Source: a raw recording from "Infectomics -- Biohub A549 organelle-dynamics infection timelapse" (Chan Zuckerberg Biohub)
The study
An archive of live A549 human lung adenocarcinoma cells carrying fluorescent reporters, imaged in 3D over time on a combined label-free and light-sheet microscope, uninfected or infected with Zika or Dengue virus. With this marker, 45 Zika fields (five wells) and 9 uninfected fields (one well) were filmed.

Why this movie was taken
It is one of many routine recordings collected to follow organelles during infection; it was not selected for what it shows. Cells in well A4 received Zika virus at MOI 5. Left panel: fluorescence, green = SEC61B (endoplasmic reticulum), magenta = pAL17 (viral infection reporter). From general knowledge, not the record, such sensors are ER-anchored and move into the nucleus when cut by the viral protease. Right panel: label-free phase of the same field, one plane. 57 frames, 30 min apart, 5 to 33 h after infection (the archive's 'hours post perturbation' is taken as the first frame's time); 0.260 µm per pixel. Frame 9 is empty and black. Fluorescence is a projection that may miss part of the cell depth, shown at gamma 0.7 with fixed contrast; bright parts can saturate. Bleaching, drift and focus are uncorrected.

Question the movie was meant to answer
Do the ER marker, the infection reporter's location and the cells' shape change over this period after Zika virus is added, and if so when and in which cells?

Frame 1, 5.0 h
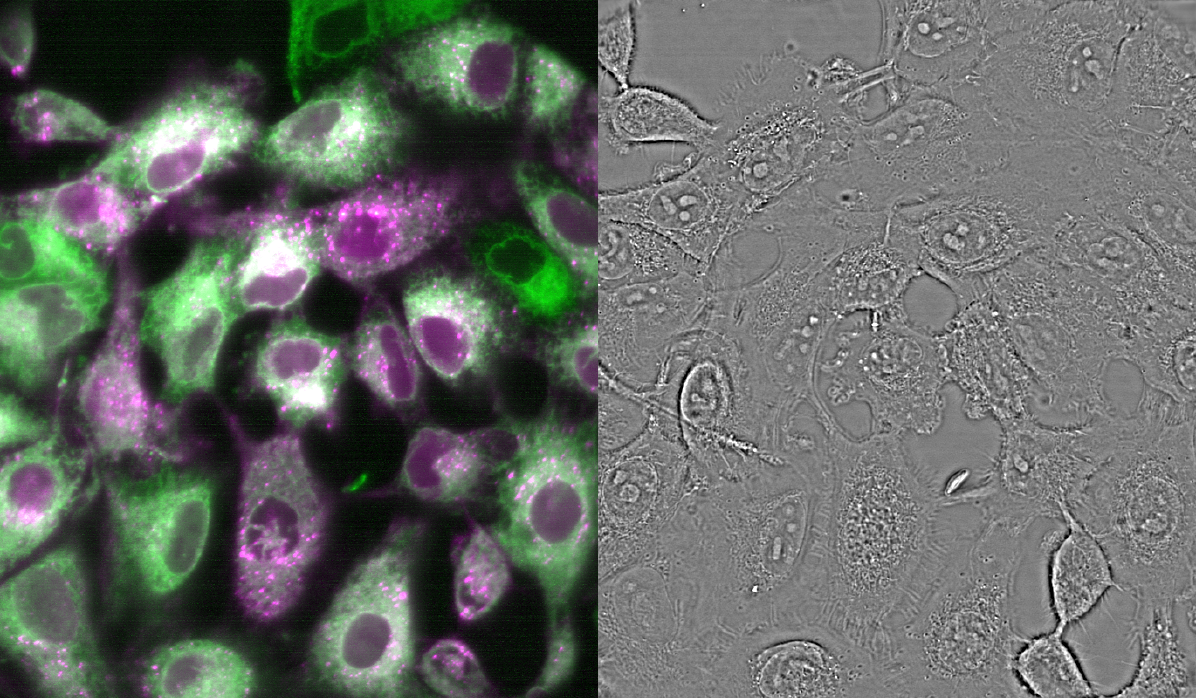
These A549 lung epithelial cells carry two reporters. SEC61B, part of the translocon through which new proteins enter the ER, marks the nuclear envelope and the ER extending from it. pAL17 is probably an ER-anchored sensor that the Zika protease NS2B-NS3 cuts, freeing its fluorescent part to enter the nucleus; a sensor of that design exists for flaviviruses (PMC9640912). Zika translates its polyprotein at the ER and, in other work, concentrates those membranes into perinuclear replication compartments (PMC10754076). The experiment therefore asks whether reporter relocation, ER reorganisation and cell shape change follow in sequence, and in which cells.

At 5 h the monolayer is largely intact and already dividing: most cells are flat and spread, with clear nucleoli in phase, while a large lower-central cell has lost a clear nuclear outline, with membrane strands crossing a reporter-poor zone, and two compact cells at lower right are joined by a bridge, probably new sisters. SEC61B outlines nuclei and fades through a fine network toward the cell edges; several cells hold dense ER beside the nucleus, which could be normal packing in thicker cytoplasm.

In most cells pAL17 overlaps the ER and collects in puncta, possibly lysosomes or aggregates. Nuclei already contain some signal, and one upper-central nucleus is strongly labelled. Uninfected cells carry a similar nuclear share, so leak or out-of-focus light is likelier than early cleavage, and only a later rise would argue for infection. At least two SEC61B-bright cells show almost no pAL17, so infection there could go unreported.

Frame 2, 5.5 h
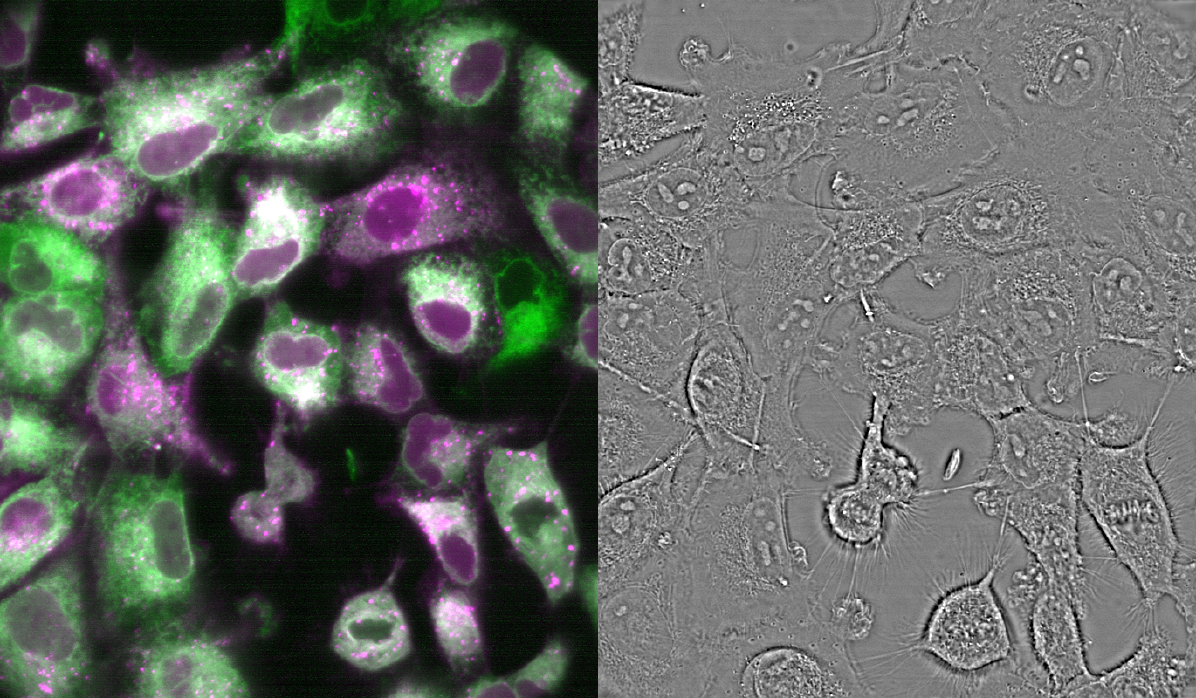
Several cells are dividing, and this explains most of the change in the field. A right-hand cell with an intact, pAL17-containing nucleus at 5 h now has a chromosome plate in phase. Its reporter has dispersed through the cytoplasm and a dark, chromosome-sized zone excludes it, as expected once the nuclear envelope breaks down. A bottom-central cell has rounded up on retraction fibres around a similar bar. The large cell with ER strands crossing its nuclear region was probably already in mitosis; two joined, rounded bodies now lie there, probably daughters, though contraction or death is not excluded.

The bridged compact pair at lower right were probably new sisters. The upper one now has a clear nucleus containing pAL17, suggesting that a soluble pool re-enters after division. This corrects my earlier test: a rise in nuclear pAL17 argues for infection only if mitotic exit is excluded.

In the non-dividing cells, reporter location and ER show no clear change, so infection effects are not yet evident.

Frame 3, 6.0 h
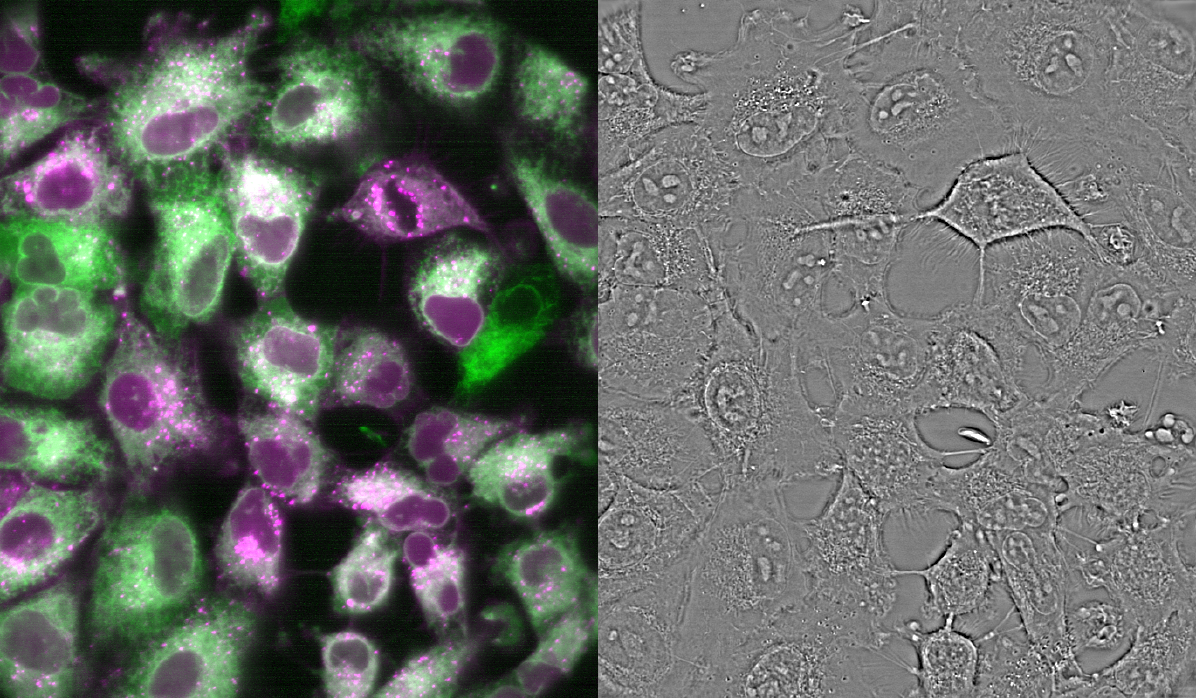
Mitosis is running to completion, so these cells still cycle about 6 h after Zika was added. The joined bodies near the centre were daughters: they have separated and flattened, each with an interphase nucleus holding pAL17, which removes my earlier alternatives of contraction or death. The right-hand metaphase cell has become two spread cells with SEC61B-lined nuclei, and the bottom-central cell has split into two that still appear linked by a thin bridge.

The nuclei of these two newest pairs hold less pAL17 than those of the older central pair, consistent with gradual import after the envelope reseals, though expression may also differ between cells.

The upper-central cell with the strongly labelled nucleus is now itself in mitosis. It has pulled in on retraction fibres, its reporter surrounds a dark chromosome-shaped gap, and puncta crowd beside it. Its nuclear pAL17 was therefore probably soluble, but whether the viral protease released it remains open. Non-dividing cells show no consistent shift in reporter or ER.

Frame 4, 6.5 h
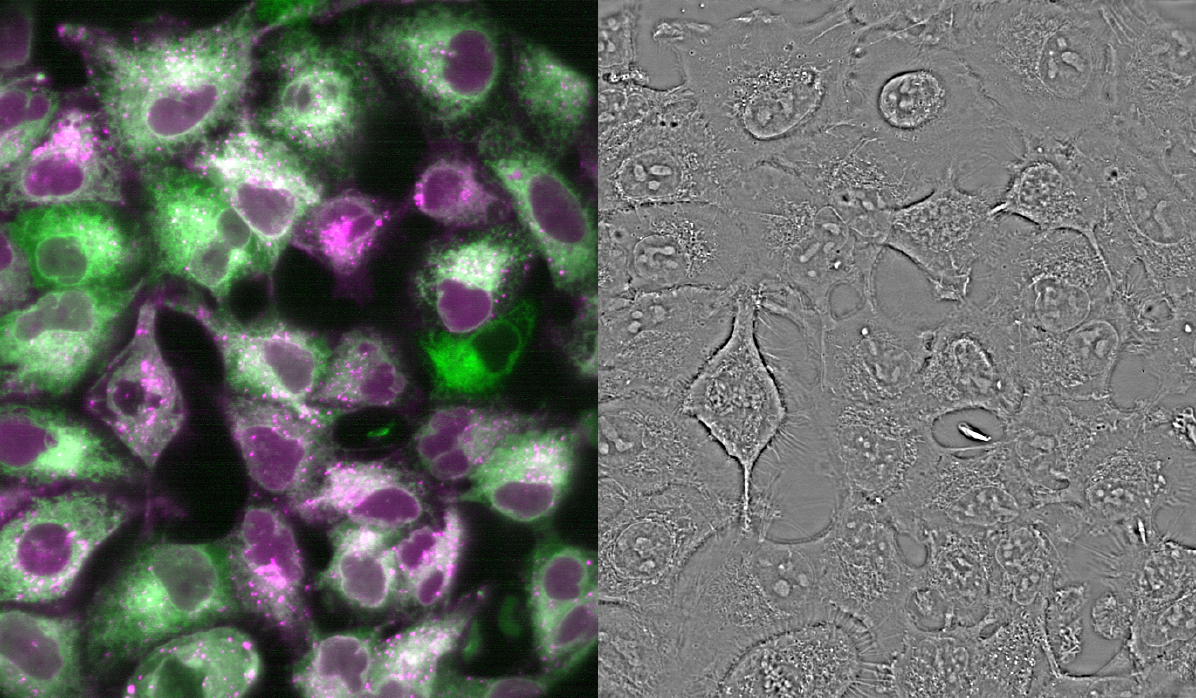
Mitosis is still the main process moving pAL17. The upper-central cell has divided into two separated daughters that are re-spreading. Both inherited reporter puncta, clustered beside the nucleus, and the right-hand daughter already has a clear nucleus containing pAL17. Within 30 minutes, then, the soluble pool can return to a rebuilt nucleus. The bottom-central sisters have flattened too, and their nuclei now hold more pAL17 than at 6 h, which supports gradual import over unequal expression.

A left-central cell with a strongly labelled nucleus is now entering division. It has shrunk to a spindle shape on retraction fibres, leaving bare substrate beside it, and its reporter has spread through the cytoplasm around a small dark, probably chromosomal, gap. The upper cell that has become compact and round in phase, and a bottom cell with a sharpened edge, may be following.

Non-dividing cells keep their ER and reporter patterns, so no protease-driven shift is evident.

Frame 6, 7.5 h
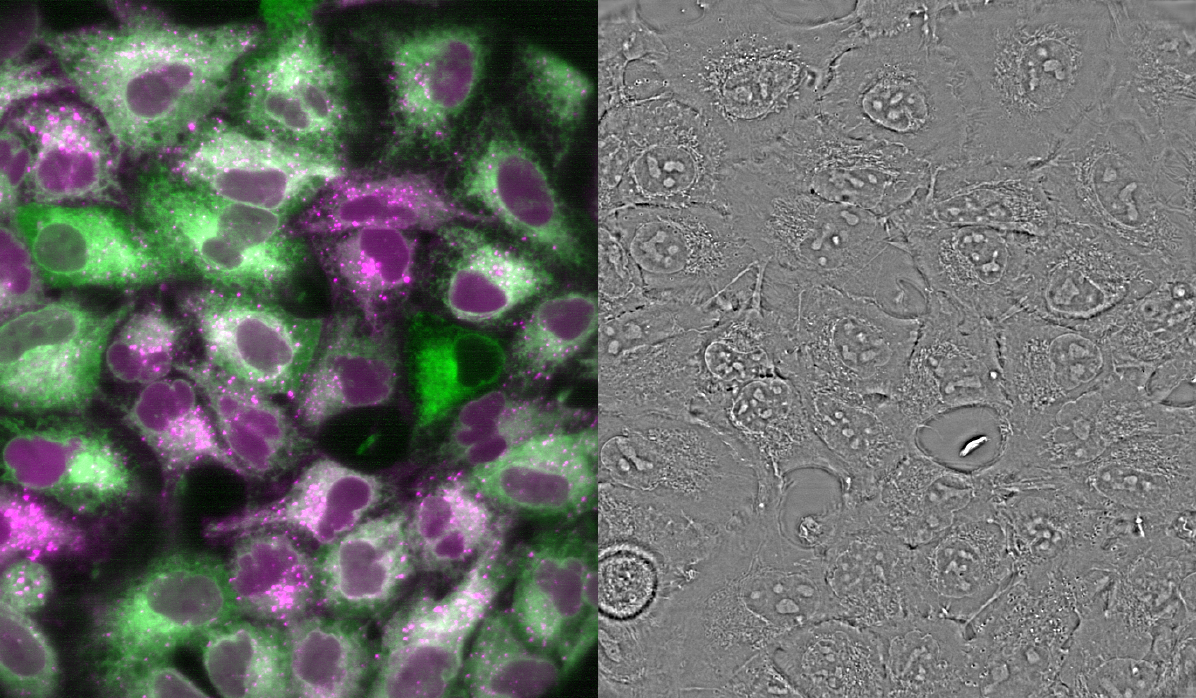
Cell division continues, with daughters spreading back over the substrate. The left-central spindle-shaped cell split into two by 7 h, and by 7.5 h each daughter has a lobed nucleus containing pAL17, with puncta clustered beside it. This repeats the release and re-import seen in earlier mitoses. The lobes probably reflect an envelope that reformed around chromosomes not yet fully merged. The upper-central sisters have flattened against each other, closing much of the gap around them. The bottom cell with the sharpened edge was probably dividing too, as two smaller nuclei now lie in its place.

A lower-left cell, flat with a labelled nucleus at 7 h, is now a small sphere with dispersed reporter. Mitotic rounding is likely, though detachment or death remains possible.

The compact upper outline I suggested might precede division instead encloses a nucleus with nucleoli, and that cell has not divided.

Non-dividing cells show no common rise in nuclear pAL17 or ER rearrangement, and the SEC61B-bright cell's nucleus stays dark, so infection remains undetected.

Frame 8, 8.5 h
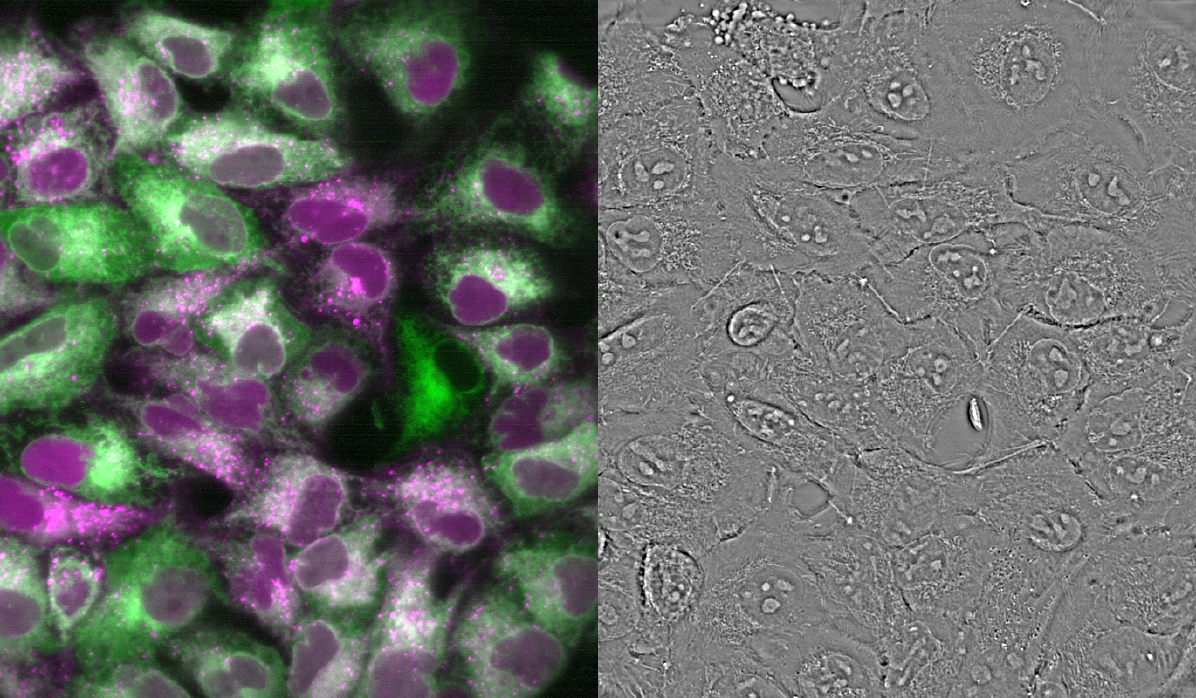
Division remains the clearest change, but one cell now shows what could be the first reporter release. The large upper-left interphase cell with one labelled nucleus at 7.5 h had pulled in on retraction fibres by 8 h, its ER and pAL17 surrounding a dark chromosomal zone; by 8.5 h two daughters with SEC61B-lined, pAL17-containing nuclei were re-spreading. The lower-left sphere became two bodies at 8 h. The visible one now has a nuclear envelope, nuclear reporter and puncta, so mitosis, rather than death, explains its rounding.

In the left-central pair, the lower daughter's lobed nucleus has smoothed into an oval while the upper one's remains lobed, so nuclear repair proceeds unevenly.

A central non-dividing cell has a newly indented nucleus facing dense ER. Zika replication sites sit beside the nucleus in other work, but a neighbour's notched nucleus smoothed over the same hour, so ordinary deformation is as likely.

Most non-dividing nuclei keep their pAL17 level. In an upper-right cell, however, nuclear signal rises by nearly half between 7.5 and 8.5 h while its ER signal falls, with the envelope intact. A related dengue protease sensor also starts entering nuclei at about 8 h (PMC9640912), so early cleavage is plausible there.

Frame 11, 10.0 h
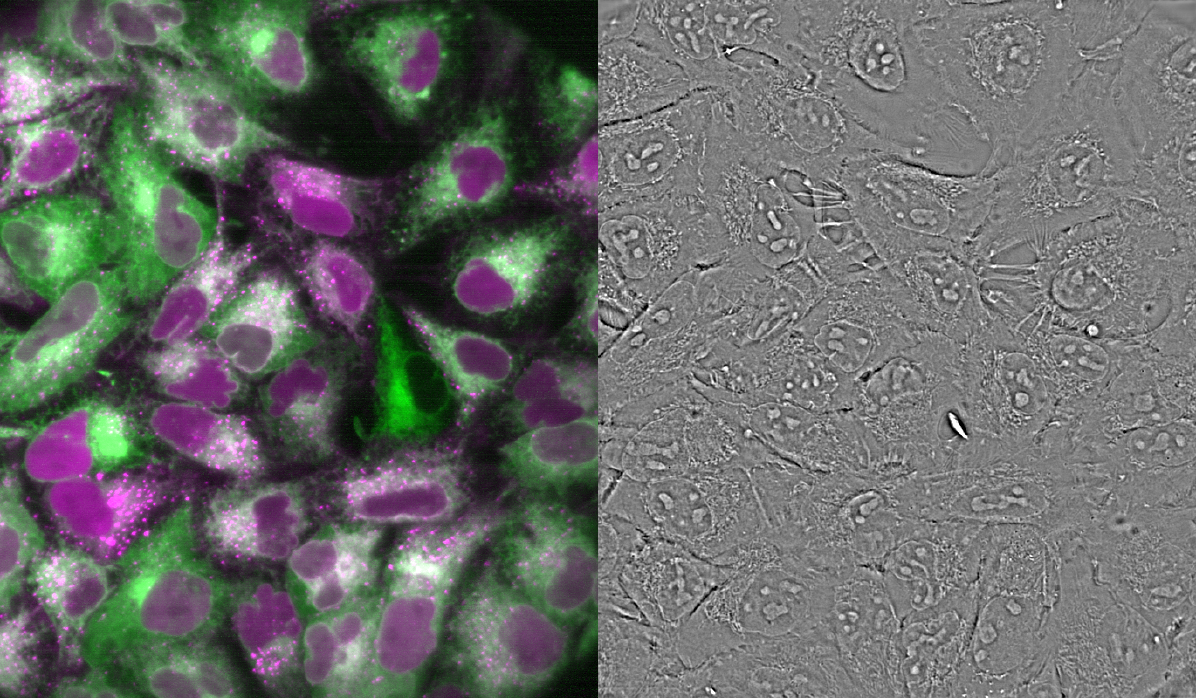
The interphase cells now begin to share a change: ER is condensing beside nuclei, and nuclei are becoming kidney-shaped or lobed where they face it. The clearest case is the left-central cell, whose broad perinuclear SEC61B patch at 8.5 h has tightened into a compact, very bright mass against its labelled nucleus. The central cell's indentation persists. Its lower-right neighbour's nucleus curves around ER and pAL17, and the SEC61B-rich cell above has gone from a smooth oval to a notched nucleus beside an ER patch that condensed by 9.5 h. Similar notches appear in upper-right and bottom cells.

This shifts the weighing toward infection: Zika gathers ER into perinuclear replication compartments in other work (PMC10754076). The masses are the better sign, because uninfected cells also have lobed nuclei but keep a reticular ER.

pAL17 has made no general jump into nuclei, but two upper-right non-dividing cells now hold as much in the nucleus as in the ER, and one of them held far less at 8.5 h. The lower-left cell has re-spread, and no clear mitosis is visible. Some cells have moved apart or narrowed, including the SEC61B-bright one, opening upper-central gaps crossed by retraction fibres, which suggests motility as much as virus damage.

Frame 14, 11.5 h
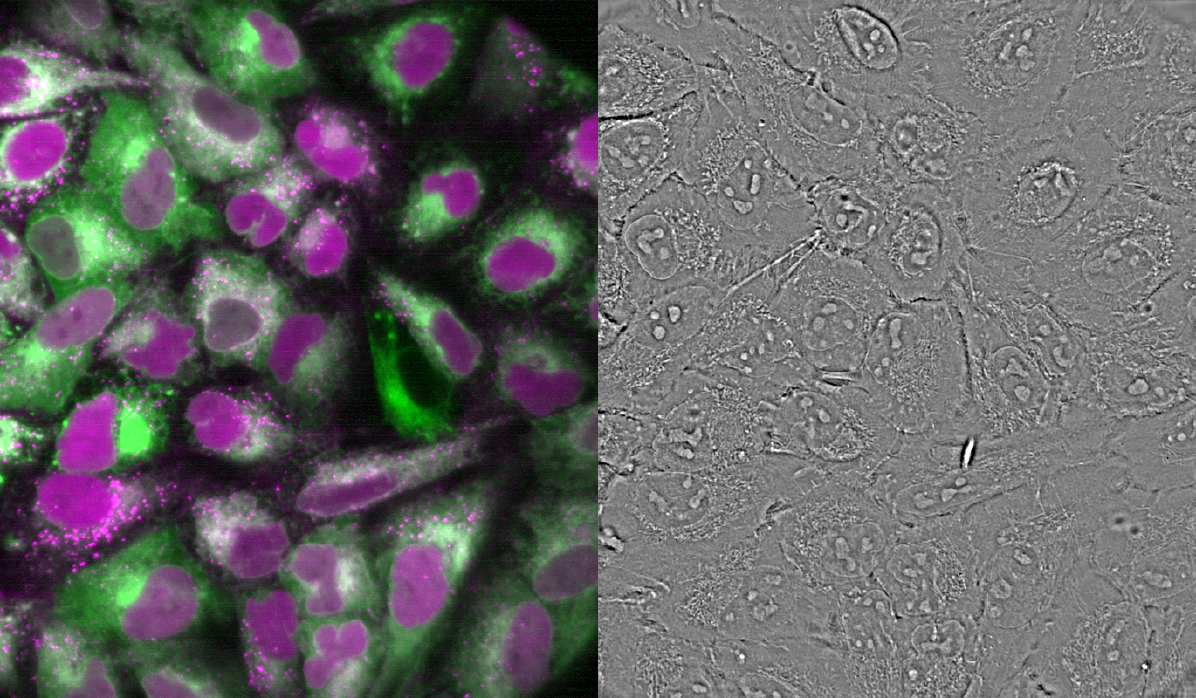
Reporter release is now visible in individual non-dividing cells, while nuclear deformation looks dynamic. The central cell's deep indentation has largely filled out, and the SEC61B-rich cell above it has regained a smoother oval nucleus although its ER patch persists. A notch alone is therefore weak evidence for infection.

Other cells pair compact ER with a bent nucleus. In three upper-central neighbours the cytoplasm draws in over the interval, while their nuclei curve around or press against ER-rich patches; one goes from a narrow fold at 10 h to a deep cleft at 11.5 h. A right-hand cell follows, its nucleus wrapping around a dense SEC61B patch as the cell contracts. Replication membranes could do this, but so could contraction itself.

In that right-hand cell nuclear pAL17 rises by more than a third between 10 and 11.5 h while the ER signal falls by about a quarter, and the spread cell below it shows the same shift. Contraction would concentrate both compartments, so protease cleavage is the better reading. An upper-left nucleus also brightens without mitosis. The central cell lags, with most of its reporter still in the ER. The SEC61B-bright cell's nucleus remains dark.

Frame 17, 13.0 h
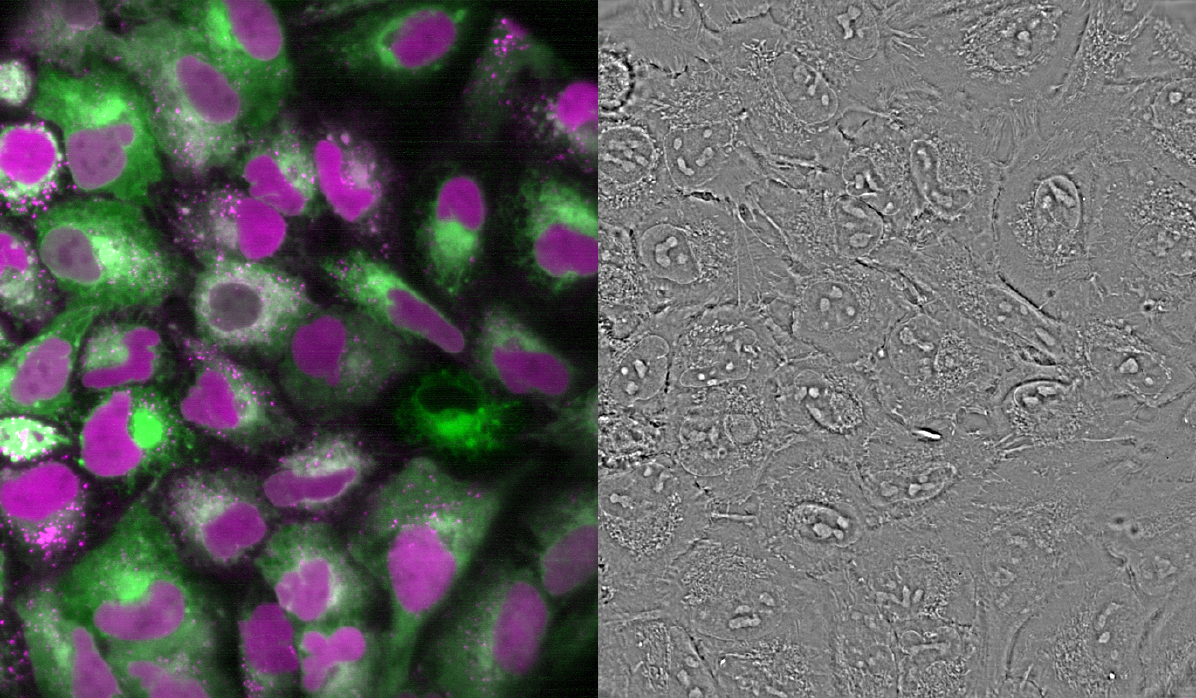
Perinuclear ER is reshaping nuclei in individual cells, and reporter release spreads cell by cell without synchrony. In the left-central cell, a compact SEC61B mass stays beside the nucleus for the whole interval, and the nucleus becomes concave around it. A neighbour's lobed nucleus bends into a crescent around paler ER, and the lower-left SEC61B-rich cell's nucleus also curves around its patch. Persistent masses like these fit replication membranes, though overexpressed SEC61B can stack ER too. The right-hand cell's deep nuclear bend has opened into an oval with ER at one end, so that deformation was reversible.

A large lower-central cell's nucleus brightens slightly while its pAL17-rich ER patch fades, with no mitosis, and an upper-central flat cell's nuclear signal rises to match its ER; both are probably cleaving. The upper-right cells that switched earlier keep bright nuclei and lose more ER reporter. The central cell keeps a dim nucleus within a labelled ER.

The SEC61B-bright cell withdrew its long process, rounded up, then re-extended a fine ER network, which argues for motility over death. Two left-edge cells are compact with dispersed reporter; mitosis or damage could explain either.

